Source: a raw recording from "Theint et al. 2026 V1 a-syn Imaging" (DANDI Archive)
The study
Lewy body dementias involve alpha-synuclein aggregates in cortical neurons and impaired visual perception. The authors inject primary visual cortex (V1) of Thy1-jRGECO1a mice with alpha-synuclein pre-formed fibrils, which seed aggregates, or a control solution, and image the awake mice through a cranial window over the following months.

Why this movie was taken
It is one of many recordings collected to compare spontaneous and visually evoked activity. Here the awake, head-fixed mouse faces a black screen 6 months after injection; the file does not say which injection it got. Two-photon imaging of upper-layer V1. Left: fluorescence of jRGECO1a, a red calcium indicator that brightens in neurons and their processes when they fire; it does not report aggregates. Right: the same field as dF/F against each pixel's 30th percentile in this clip, black 0% to white +74%; faint flickering grain is photon noise. 150 frames, 0.4 s apart (4 raw frames averaged), 59.6 s cut from a longer recording; 1.1 µm pixels. Frames were smoothed and rigidly aligned; motion in depth remains, bleaching is uncorrected, and brief events are blurred.

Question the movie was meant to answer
Which neurons or processes change in brightness without a visual stimulus, when, and how are these changes distributed across the field and over time?

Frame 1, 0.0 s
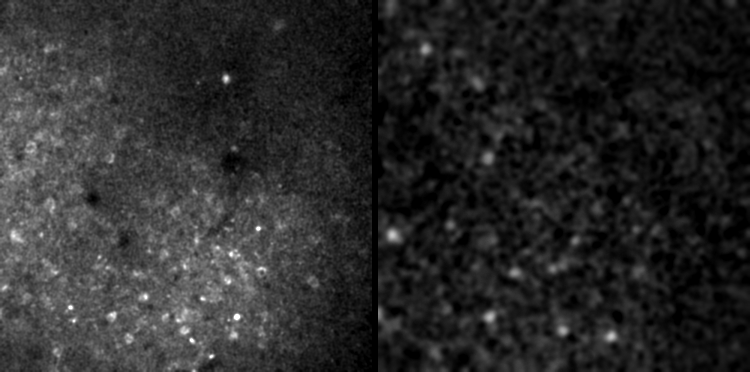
Excitatory neurons in upper-layer V1 carry jRGECO1a, driven by the Thy1 promoter. When a neuron fires, calcium enters through voltage-gated channels and binds the indicator, which brightens within tens of milliseconds. In V1 of Thy1-jRGECO1a mice the signal halves in roughly 110 to 180 ms once a visual response ends [PMC6181368], so a finished burst can be nearly gone one frame later. Several cell bodies appear as rings because the indicator is largely excluded from their nuclei. The haze between them is neuropil, the unresolved dendrites and axons. The round dark gaps are probably blood vessels, and the broad dim area toward one corner may reflect a vessel overhead or weaker labelling.

With only a black screen to see, the cortex still generates activity through recurrent connections, thalamic input and arousal. The experiment asks how seeded alpha-synuclein alters this activity, but neither aggregates nor the injected material can be read from this clip.

At this moment somatic activity is sparse: about ten scattered, soma-sized spots stand above their own baselines, several matching modest cell bodies. The neuropil sits about 8% above baseline across the field, dim area included, so a shared input may accompany them. Some of the brightest compact spots, including the isolated one in the dim area, show little dF/F. Their brightness therefore does not indicate current firing; they may be strongly expressing cells or indicator trapped in lysosomes, where jRGECO1a accumulates [PMC4846379]. One frame cannot show whether the active cells are rising or decaying.

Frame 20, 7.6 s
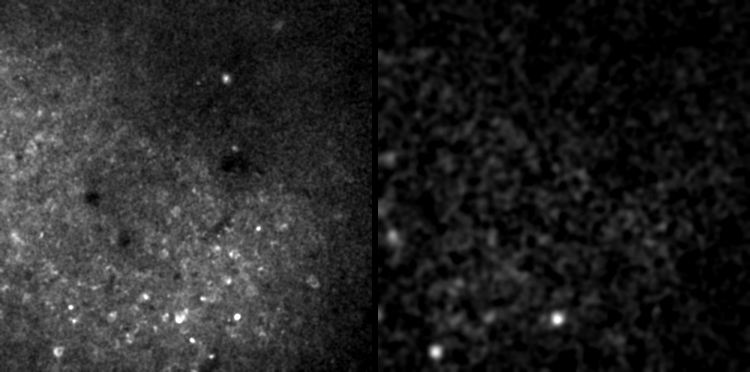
The network fires in small, changing groups instead of sustaining one active ensemble. Nearly all the cells active at the start return to baseline by 1.2 s, as expected once firing stops and calcium is cleared, so the first frame caught a brief episode. The neuropil falls with them, from about 8% above baseline to 1%, which suggests that the shared input waned too.

Different cells then take turns: a central soma fires strongly at 2.0 s and is gone within a second, a close pair near the large vessel follows weakly at 4.0 s and a ring-shaped soma at 5.2 s. Two upper-left neurons respond strongly in sequence, one at 5.6 s and, as it fades, its neighbour at 6.0 s. Some neurons recur: that neighbour was active at the start, the left-edge cell from the start rises again at 7.6 s, and the cell near the lower edge that was weakly active at 2.0 to 2.4 s brightens much more strongly. The other strong response at 7.6 s comes from a neighbour of an initially active cell.

These are probably short spike bursts. The resting pattern of rings and spots stays essentially unchanged throughout, so focus explains little of this turnover.

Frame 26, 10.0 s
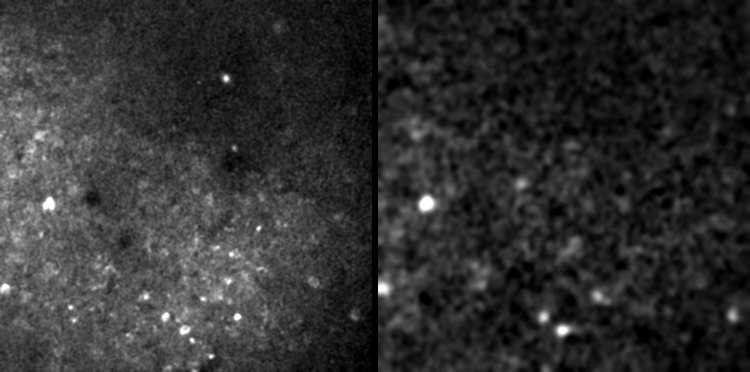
The network falls almost silent, then recruits a larger group of neurons. Both strong responses at 7.6 s are gone by 8.0 s, when one elongated central spot, perhaps a soma with its proximal dendrite, is the main active structure. The recurrent left-edge cell is the strongest response at 8.8 s.

At 9.2 s several separated neurons brighten together above neuropil raised about 9%, suggesting shared recurrent or arousal-related drive. Two beside the left vessels take different courses: one fades by 9.6 s, while the other vanishes and returns as the strongest response at 10.0 s. A lower neuron does the same, strong at 9.2 s, weak at 9.6 s and strong again at 10.0 s, and the neuropil dips and recovers with them. By then a left-edge cell, the lower neuron with a close partner and a ring-shaped soma at the far side are also active, so participation is broad but sparse.

Two volleys about 0.8 s apart explain this best. In Thy1-jRGECO1a mice the signal halves in 110 to 180 ms [PMC6181368], so calcium from the first volley could largely clear in the 0.4 s between frames. The tissue drifts slightly over these two seconds, but gradually, and not in step with the dip and return.

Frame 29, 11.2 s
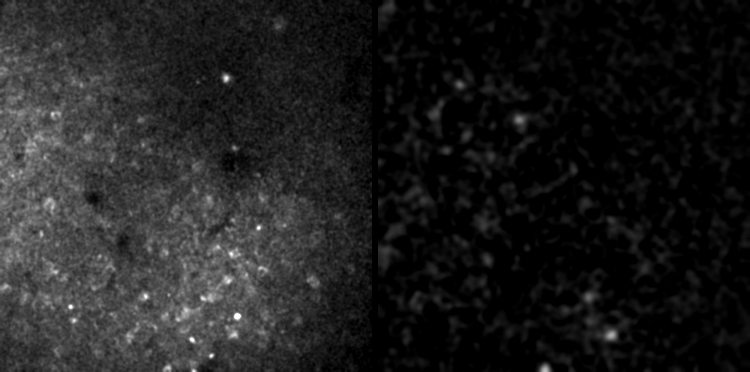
The shared episode winds down cell by cell, and the network is nearly quiet again by 11.2 s. The lower pair fades first: one cell is gone by 10.4 s and the other is dim. The vessel-side neuron and the left-edge cell still saturate the dF/F scale then, weaken by 10.8 s and reach baseline by 11.2 s. Other neurons join as these fade: an upper-left cell peaks around 10.4 to 10.8 s, and one between two vessels rises from a faint signal to a clear peak at 10.8 s, then drops. This staggering suggests that neurons share a period of raised drive but spike at different moments within it.

The vessel-side neuron holds its response for about 0.8 s before falling, much longer than the indicator takes to decay, so it probably kept spiking until about 10.8 s and then cleared its calcium. It remains visible afterwards as a dim ring. The neuropil falls from about 11% above baseline at 10.0 s to 1% at 11.2 s, consistent with reduced population input. Only a few spots remain, the brightest at the lower edge.

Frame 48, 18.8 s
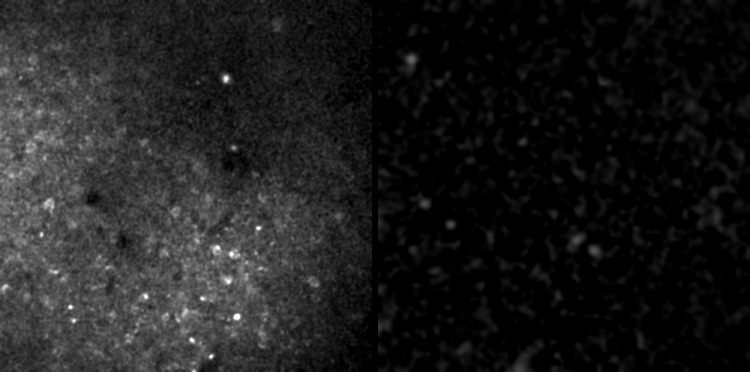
The network recruits a second, longer run of groups, and many of the same neurons keep returning. A lower neuron active at 10.0 s leads at 12.0 s as neuropil rises about 8%. At 12.4 s the ring-shaped soma beside the left vessel, the strong responder at 10.0 s, fills in and saturates the dF/F scale again, consistent with a dense spike burst. It steps down over about a second, so some spikes probably continue, and rises more modestly at 14.4 and 16.4 s. Its smaller neighbour stays raised almost continuously from 12.4 to 17.6 s, which suggests repeated firing.

Three adjacent central spots trade dominance: the middle one saturates at 12.8 to 13.2 s, the far one takes over from 13.6 to 14.4 s, both are strong at 16.8 s, and the one nearest the vessel leads at 17.6 s. They probably share input but spike separately. A lower-right soma is raised from 14.4 to 15.6 s. At 16.8 s another cell right beside the left vessel fires strongly together with the central pair, the clearest joint response of this stretch. This recurrence qualifies my earlier picture of different cells simply taking turns.

The neuropil rises again at 17.6 to 18.0 s, about 8 to 9%, with only a lower-left cell firing strongly, which fits subthreshold or axonal input. By 18.8 s it is at baseline and only weak spots remain.

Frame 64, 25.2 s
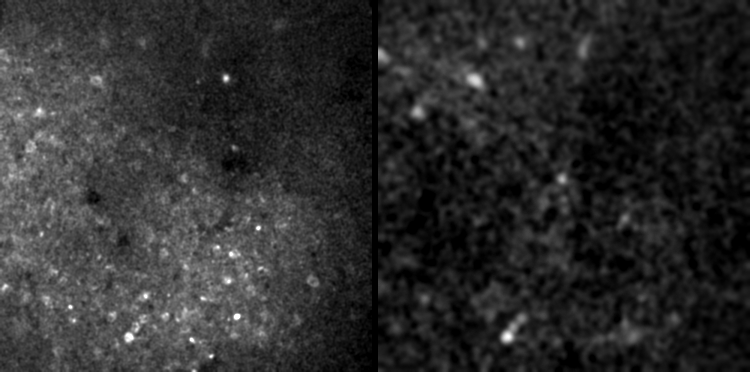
Activity passes between small groups of neurons, pauses, then reappears over a wider territory. At 20.0 s the ring-shaped soma beside the left vessel fires strongly again while its smaller neighbour is also raised. By 20.8 s it is near baseline and a lower neuron dominates. Almost nothing stands above baseline at 21.6 s. At 22.0 to 22.4 s an elongated structure between the two vessels leads, probably the between-vessel neuron that responded at 9.2 and 10.8 s, with weaker spots farther up the left side. Only faint responses remain at 22.8 to 23.6 s.

Neuropil is raised about 7% at 24.0 s with few strong somata, but it collapses over the lower field by 24.4 s. It rises again at 24.8 s and reaches about 10% at 25.2 s, when an upper-left group, a central cell and a close lower pair are active; the lower pair and one upper-left soma have already started at 24.8 s. The population therefore receives two separate waves of input, and only the second recruits many cell bodies, rather than building up steadily.

The ring-shaped soma beside the vessel is hard to find at 24.0 to 25.2 s. Its own signal is at or just below baseline against bright neuropil, and the rest of the resting pattern is unchanged, so a large focus shift is unlikely. The streak in the dim area at 25.2 s is a single-frame event and may be a process.

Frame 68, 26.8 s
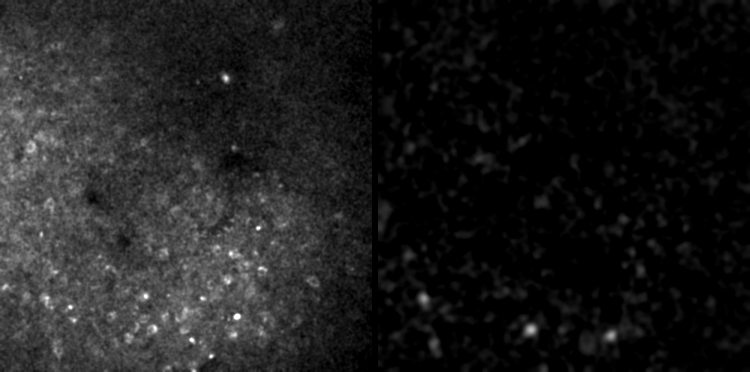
The wider recruitment breaks up and firing contracts to a few neurons in the lower part of the field. One upper-left soma and the brightest cell of the lower pair lose nearly all their signal by 25.6 s, as a finished burst should. The strongest upper-left neuron falls more gradually, and the central cell is still as strong at 25.6 s as at 25.2 s before fading by 26.4 s, so these two probably kept firing longer.

As these decay, other neurons take over. A lower central cell and a ring-shaped soma farther right brighten at 26.0 s. At 26.4 s the weaker member of the earlier lower pair appears to rise again and is the strongest response, beside a neighbour that was not in that pair. By 26.8 s only the neighbour remains strong, joined by another lower cell and a weaker one toward the left, so nearby cells fire in overlapping but separate bouts.

The neuropil empties unevenly. At 25.6 s it is still about 9% above baseline in the upper left but almost at baseline in the lower field, then it falls everywhere by 26.8 s. The resting pattern of rings and spots does not change across this decline, so waning, regionally uneven input explains it better than tissue movement.

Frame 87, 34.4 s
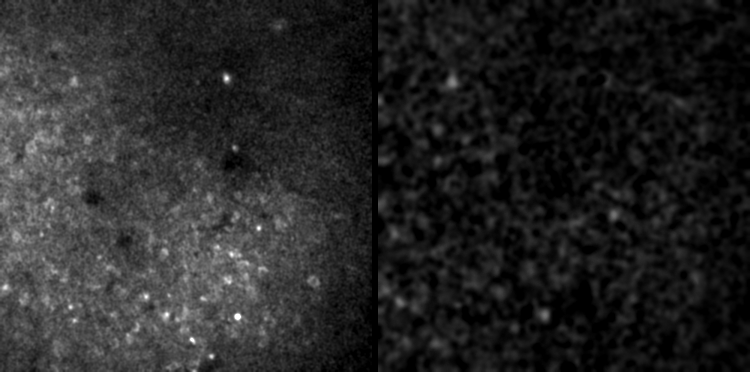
The network drops to one of its quietest moments, then resumes with brief single-cell bursts on the left and in the lower field. At 27.2 s no soma fires clearly and neuropil falls about 7% below baseline everywhere; fine structure stays in place, so shared input probably paused. Weak lower cells return by 28.0 s.

Neuropil then rises, most in the upper left, at 29.2 s, and at 29.6 s a lower-left neuron fires strongly for one frame. A lower central neuron responds at 30.4 s alongside another farther right, a lower-left one at 31.6 s and a different lower cell at 33.2 s. At 33.6 s the ring-shaped soma beside the left vessel jumps to saturation of the dF/F scale, the strongest response of this stretch. It is only modestly raised at 34.0 s and back at baseline by 34.4 s, a fall that matches the indicator's fast decay [PMC6181368] after a single short burst.

A more even neuropil rise of about 6% at 34.4 s has little strong firing in cell bodies, as shared axonal and dendritic input could produce. The ring-shaped soma is clearer at 28.0 and 33.2 s because it is itself slightly raised then, and it fades into the brighter neuropil at 29.2 and 34.4 s. Tissue may have shifted briefly at 29.2 s; movement-linked arousal could also contribute.

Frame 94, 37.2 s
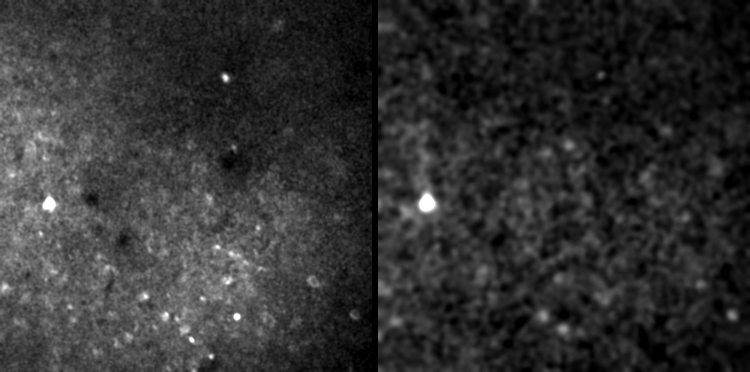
Firing passes from a small lower-field group to one neuron left of the left vessel, which gives an exceptionally strong response. Activity is sparse at first, with only weak somata at 34.8 s. A cell at the lower edge is then active from 35.2 to 36.4 s, which suggests repeated or sustained firing, and two close neighbours join it at 36.4 s. All three are weak or at baseline by 36.8 s, and the pair is raised again at 37.2 s. Because the indicator's signal can mostly decay within 0.4 s, two short bursts explain this loss and return.

The neuron by the vessel shows almost nothing at 36.8 s, then saturates the dF/F scale within 0.4 s over a wider area than in any earlier burst. That jump probably reflects a dense spike burst. A faint streak leading from the soma may be a dendrite filling with calcium. The neuropil rises across the field as well, to about 12% above baseline, while several other somata respond, consistent with shared input. The resting pattern also starts to shift slightly from 36.4 s, so a change of focus may add a little to both increases.

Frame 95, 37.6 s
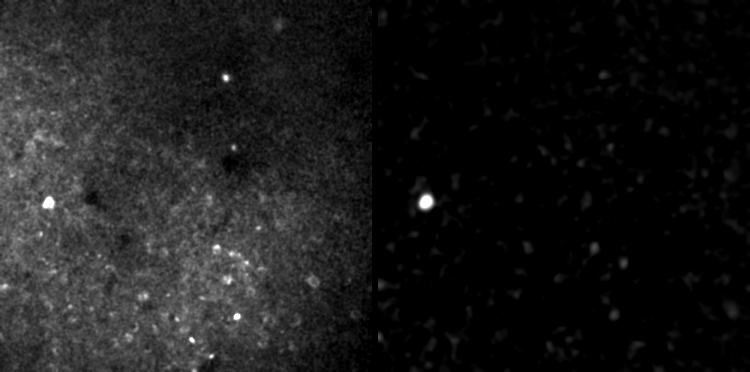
The neuron left of the left vessel stays strongly active while the activity around it collapses. Its soma still saturates the dF/F scale 0.4 s after its sudden rise, so the response outlasts one frame. With an indicator that halves its signal in well under 0.2 s, this points to continued spiking, although saturation hides the exact course.

The neuropil drops from about 12% above baseline to 4% below it across nearly the whole field, including the dim area, and the weakly raised lower pair disappears. Waning shared input could do this within 0.4 s, and a similar low at 27.2 s came without any change in fine structure. Here, however, a far-side ring-shaped soma also fades as small spots near the large vessel and in the lower centre sharpen. The tissue has therefore probably moved in depth as well, and the two contributions cannot be separated in this frame.

The soma's pointed end and the faint streak are also lost. A thin dendrite could clear calcium faster than its soma, but it may simply have left focus.

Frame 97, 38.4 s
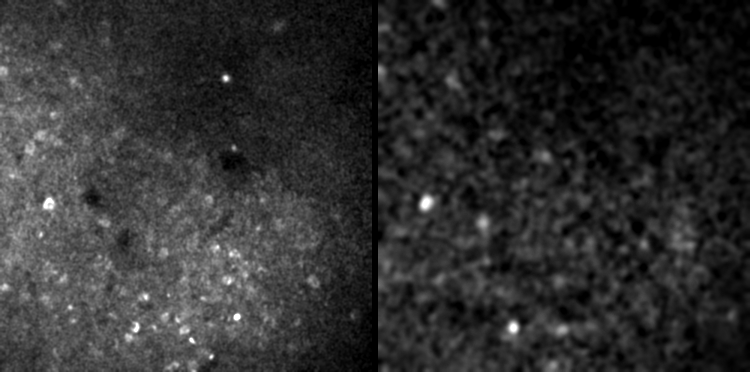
The strongly active neuron left of the left vessel passes its peak while other neurons join in. Its dF/F still saturates at 38.0 s, but the response is smaller at 38.4 s and the soma looks like a ring again, with a dark nucleus. A response that has weakened only slightly about 1.2 s after the jump is far slower than the indicator's own decay, so the neuron probably keeps firing, at a falling rate.

The neuron between the two left vessels rises at 38.0 s and stays moderately raised. An upper-left cell with a short process-like tail also brightens then, but is near baseline by 38.4 s, when a ring-shaped lower neuron becomes strong beside a weaker neighbour. Firing thus spreads to separated cells with staggered timing.

The neuropil recovers patchily at 38.0 s and more widely, to about 11% above baseline, at 38.4 s, less so in the dim area. Renewed shared input could raise it, in keeping with the extra somata. The vessels darken and several lower rings sharpen together, so a partial return of focus may contribute too.

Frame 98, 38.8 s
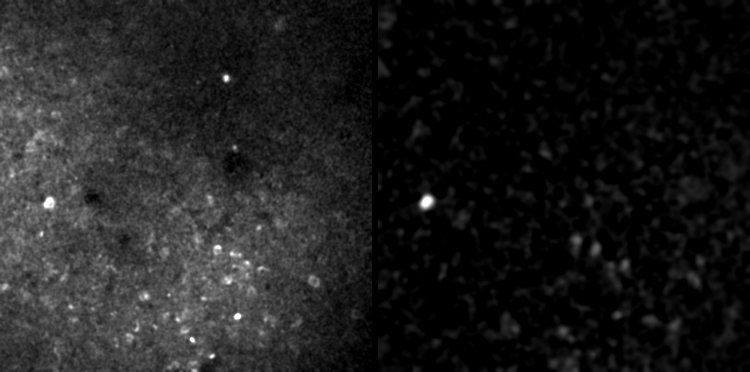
The neuron left of the left vessel stays strongly active while almost everything around it drops out. Its soma is broadly filled and its response is about as large as at 38.4 s, though smaller than at its peak. Further spikes probably keep its calcium high about 1.6 s after the jump.

The lower neuron that had just responded strongly falls to a trace within 0.4 s, and its bright ring almost disappears. The neuron between the left vessels fades too, and the neuropil falls from about 11% above baseline to baseline across nearly the whole field. In Thy1-jRGECO1a mice a finished burst loses most of its signal in this time [PMC6181368], so calcium clearance and waning input can account for these losses. The resting pattern is still unsettled after the shift at 37.6 s, so tissue movement may add to them, but it is not needed to explain the lower neuron's brief response.

Several central-lower somata are weakly raised, but some sharpen at the same time, so new firing there is uncertain.

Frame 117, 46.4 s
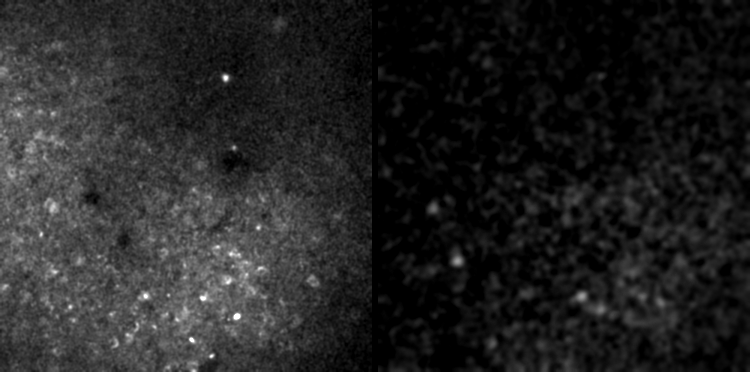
The network moves from one dominant neuron to a close pair, pauses, then re-engages the same neuron for several seconds. The cell left of the left vessel steps down through 39.2 and 39.6 s and is only weakly raised by 40.0 s. Two adjacent somata in the lower centre then saturate the dF/F scale, with weaker scattered cells. One of the pair was already faintly raised at 38.8 s, so that rise was probably new firing, not only focus.

At 41.2 s almost every soma is quiet. Bright structure remains where the pair fired and the left cell is a dim ring, so calcium clearance probably explains much of the loss.

The left cell responds again at 42.4 s and strengthens at 42.8 s as three nearby cells join. It dips at 43.6 s, while two of those neighbours stay active, and then saturates at 44.4 to 44.8 s, which suggests renewed bursts with shared local input. It is falling by 45.2 s, when a central neuron, faint at 42.4 s, leads. At 46.0 s a strong spot appears at the left cell's far side, slightly off its centre and so perhaps an adjoining cell, together with a lower-left neuron.

By 46.4 s firing is modest. A lower central cell active at 42.4 s recurs beside a neighbour, while the lower-right neuropil rises diffusely, with that side about 9% above baseline and the upper left at baseline, as regional input could produce.

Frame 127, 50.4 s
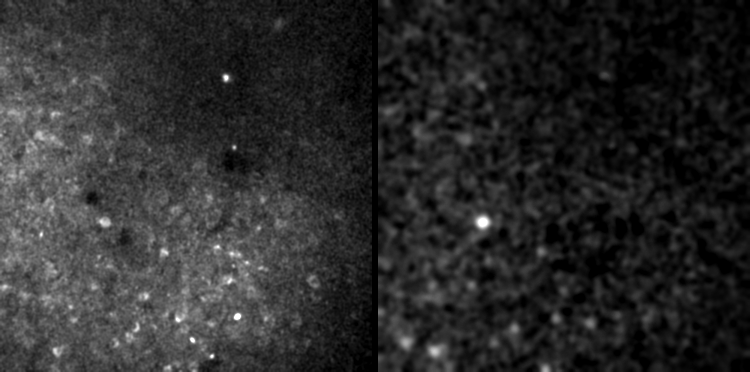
The network stays mostly quiet for about three seconds, then a few left-side neurons fire. The somata active at 46.4 s are near baseline by 47.2 s, and only moderate, separate responses follow: a central ring-shaped cell and an elongated lower structure appear at 47.6 s and strengthen at 48.0 s, then a lower central soma rises at 48.4 s. Diffuse neuropil rises about 8% at 48.4 s, drops at 48.8 s and rises again at 49.2 s, mainly in the upper left, with little somatic firing, so neither rise led directly to broad recruitment.

Two lower cells rise first, at 50.0 s, and one of them strengthens at 50.4 s. The neuron between the vessels shows no clear response at 50.0 s but saturates the dF/F scale at 50.4 s, roughly doubling its brightness, probably after a dense spike burst. It also responded at 9.2, 10.8, 22 and 38 s, so this is a recurring cell. A faint streak from its soma may be a dendrite carrying calcium. Weaker lower somata join as neuropil rises about 8%, most on the left, consistent with shared input.

The ring-shaped soma beside the vessel was itself mildly raised at 49.2 and 49.6 s, so calcium clearance can explain why its ring is now hard to find. The resting pattern does shift at 49.6 and 50.4 s, so a small change of focus may exaggerate the between-vessel neuron's jump.

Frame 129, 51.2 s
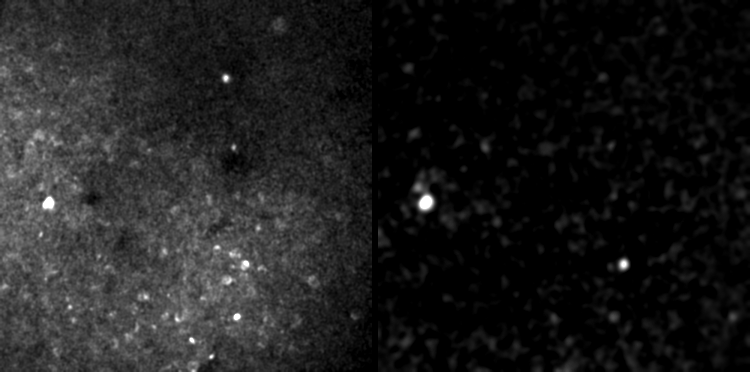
Firing passes from the neuron between the left vessels to a cell left of them, which keeps climbing while most other activity falls away. That cell, probably the same one that dominated at 37 s, is a bright ring at 50.8 s beside a weaker neighbour. By 51.2 s its soma looks solid and saturates the dF/F scale over a larger area, while the neighbour fades. A rise over two frames against a falling background points to continued spiking that adds calcium faster than the cell clears it.

A lower-right neuron also stays strong in both frames, whereas an upper-left cell and one at the far edge are prominent only at 50.8 s.

The neuron between the vessels goes from saturation to a faint signal in 0.4 s and its soma nearly disappears. Brief firing that stopped soon after it began would do this, because in Thy1-jRGECO1a mice the signal halves in 110 to 180 ms [PMC6181368], and the same neuron has dropped as abruptly after earlier responses. The neuropil falls from about 7% above baseline to baseline at 51.2 s, probably as shared input wanes; small tissue shifts around this time may add to it.

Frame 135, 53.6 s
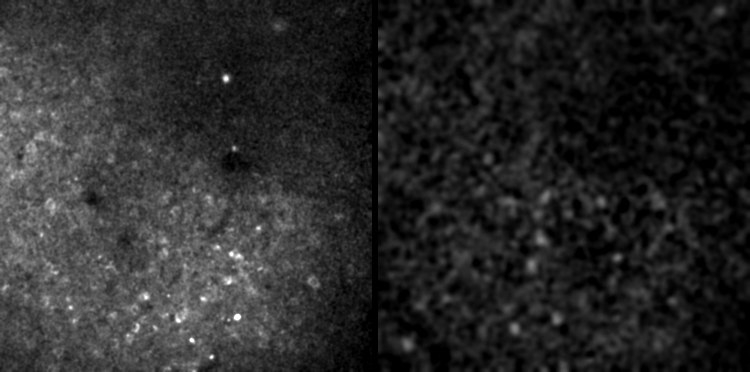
The network falls from one dominant neuron into about a second of near silence, then its neuropil brightens again without strong somatic firing. The cell left of the left vessel still saturates the dF/F scale at 51.6 s, is only weakly raised at 52.0 s and reaches baseline by 52.4 s. Its soma remains a dim ring, so calcium clearance after spiking stops probably explains this fall, which is as fast as expected for the indicator in these mice. The lower-right neuron, strong at 51.2 s, drops to a trace by 51.6 s, and the end of its firing is enough to explain that.

From 52.4 to 53.2 s almost no soma stands above baseline, and neuropil lies 8% below baseline at first and 3% below at the end. The rings and bright spots keep their positions and contrast, so this is unlikely to be loss of focus and fits a pause in shared input. At 53.6 s neuropil rises across the field to about 8% above baseline, less in the dim area, with only a few modest central and lower somata. Subthreshold or axonal input could produce this. The left ring stays visible and the resting pattern is unchanged, so a focus shift is unlikely to be the cause.

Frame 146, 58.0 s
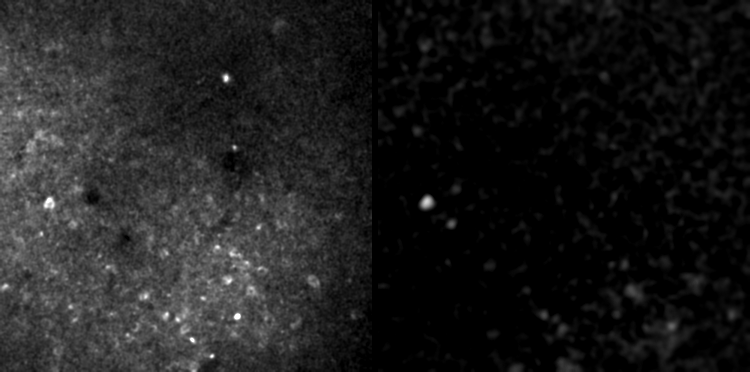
The cortical network turns the diffuse rise into sparse firing that passes between neighbours around the left vessels. Neuropil is still raised at 54.0 to 54.4 s, mainly in the upper left, when the smaller neighbour of the dominant left-vessel cell is active. The dominant cell climbs from 54.8 s and peaks at 55.6 s while the neuropil is back at baseline. It is weaker at 56.0 s, when a neuron between the vessels, two upper-left somata and two lower-right ones join a second neuropil rise.

All of these drop to near baseline by 56.4 s. The indicator is fast enough for that if firing stopped, but the resting pattern shifts between 56.0 and 56.8 s, so movement in depth probably contributes. The neuron between the vessels then fires strongly at 56.8 s, with cells in the upper left and at the far edge, and is fading at 57.2 s.

At 57.6 s the dominant cell jumps back to saturation together with a close lower pair and the far-edge cell, above neuropil raised about 8%. By 58.0 s the lower pair is gone and the dominant cell is already falling beside its weaker neighbour, with neuropil at baseline. This joint burst is the strongest co-activation of the stretch, and shared input could explain it and the recurrences before it.

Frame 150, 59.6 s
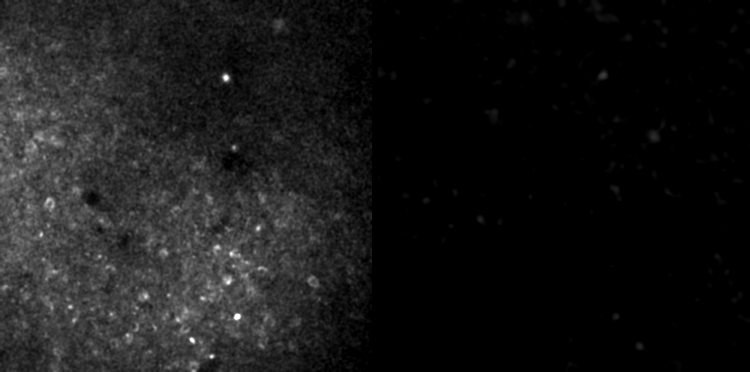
The network passes through one last staggered bout of sparse firing and ends almost silent. The dominant left-vessel cell steps down from 58.0 s to a trace at 59.2 s and a dim, still visible ring at 59.6 s. This decline takes over a second, several times longer than the indicator's decay, so its firing probably tapers off rather than stopping at once. As it decays, a lower-right neuron, barely raised at 58.0 s, fires strongly at 58.4 s amid raised local neuropil, which suggests shared local input. At 58.8 s that neuron has faded, and a cell near the large vessel, a central soma and several lower-right spots are moderately active. A neuron near the lower edge is weak then but leads at 59.2 s.

By 59.6 s that neuron has lost its signal and neuropil sits about 8% below baseline almost everywhere. The rings and spots stay in place through this drop, as they did at 27.2 and 52.4 s, so waning shared input is a better explanation than tissue movement. Across the minute, spontaneous activity came as brief, overlapping bouts in recurring neurons, mostly left and lower; the injection's effect remains unreadable.

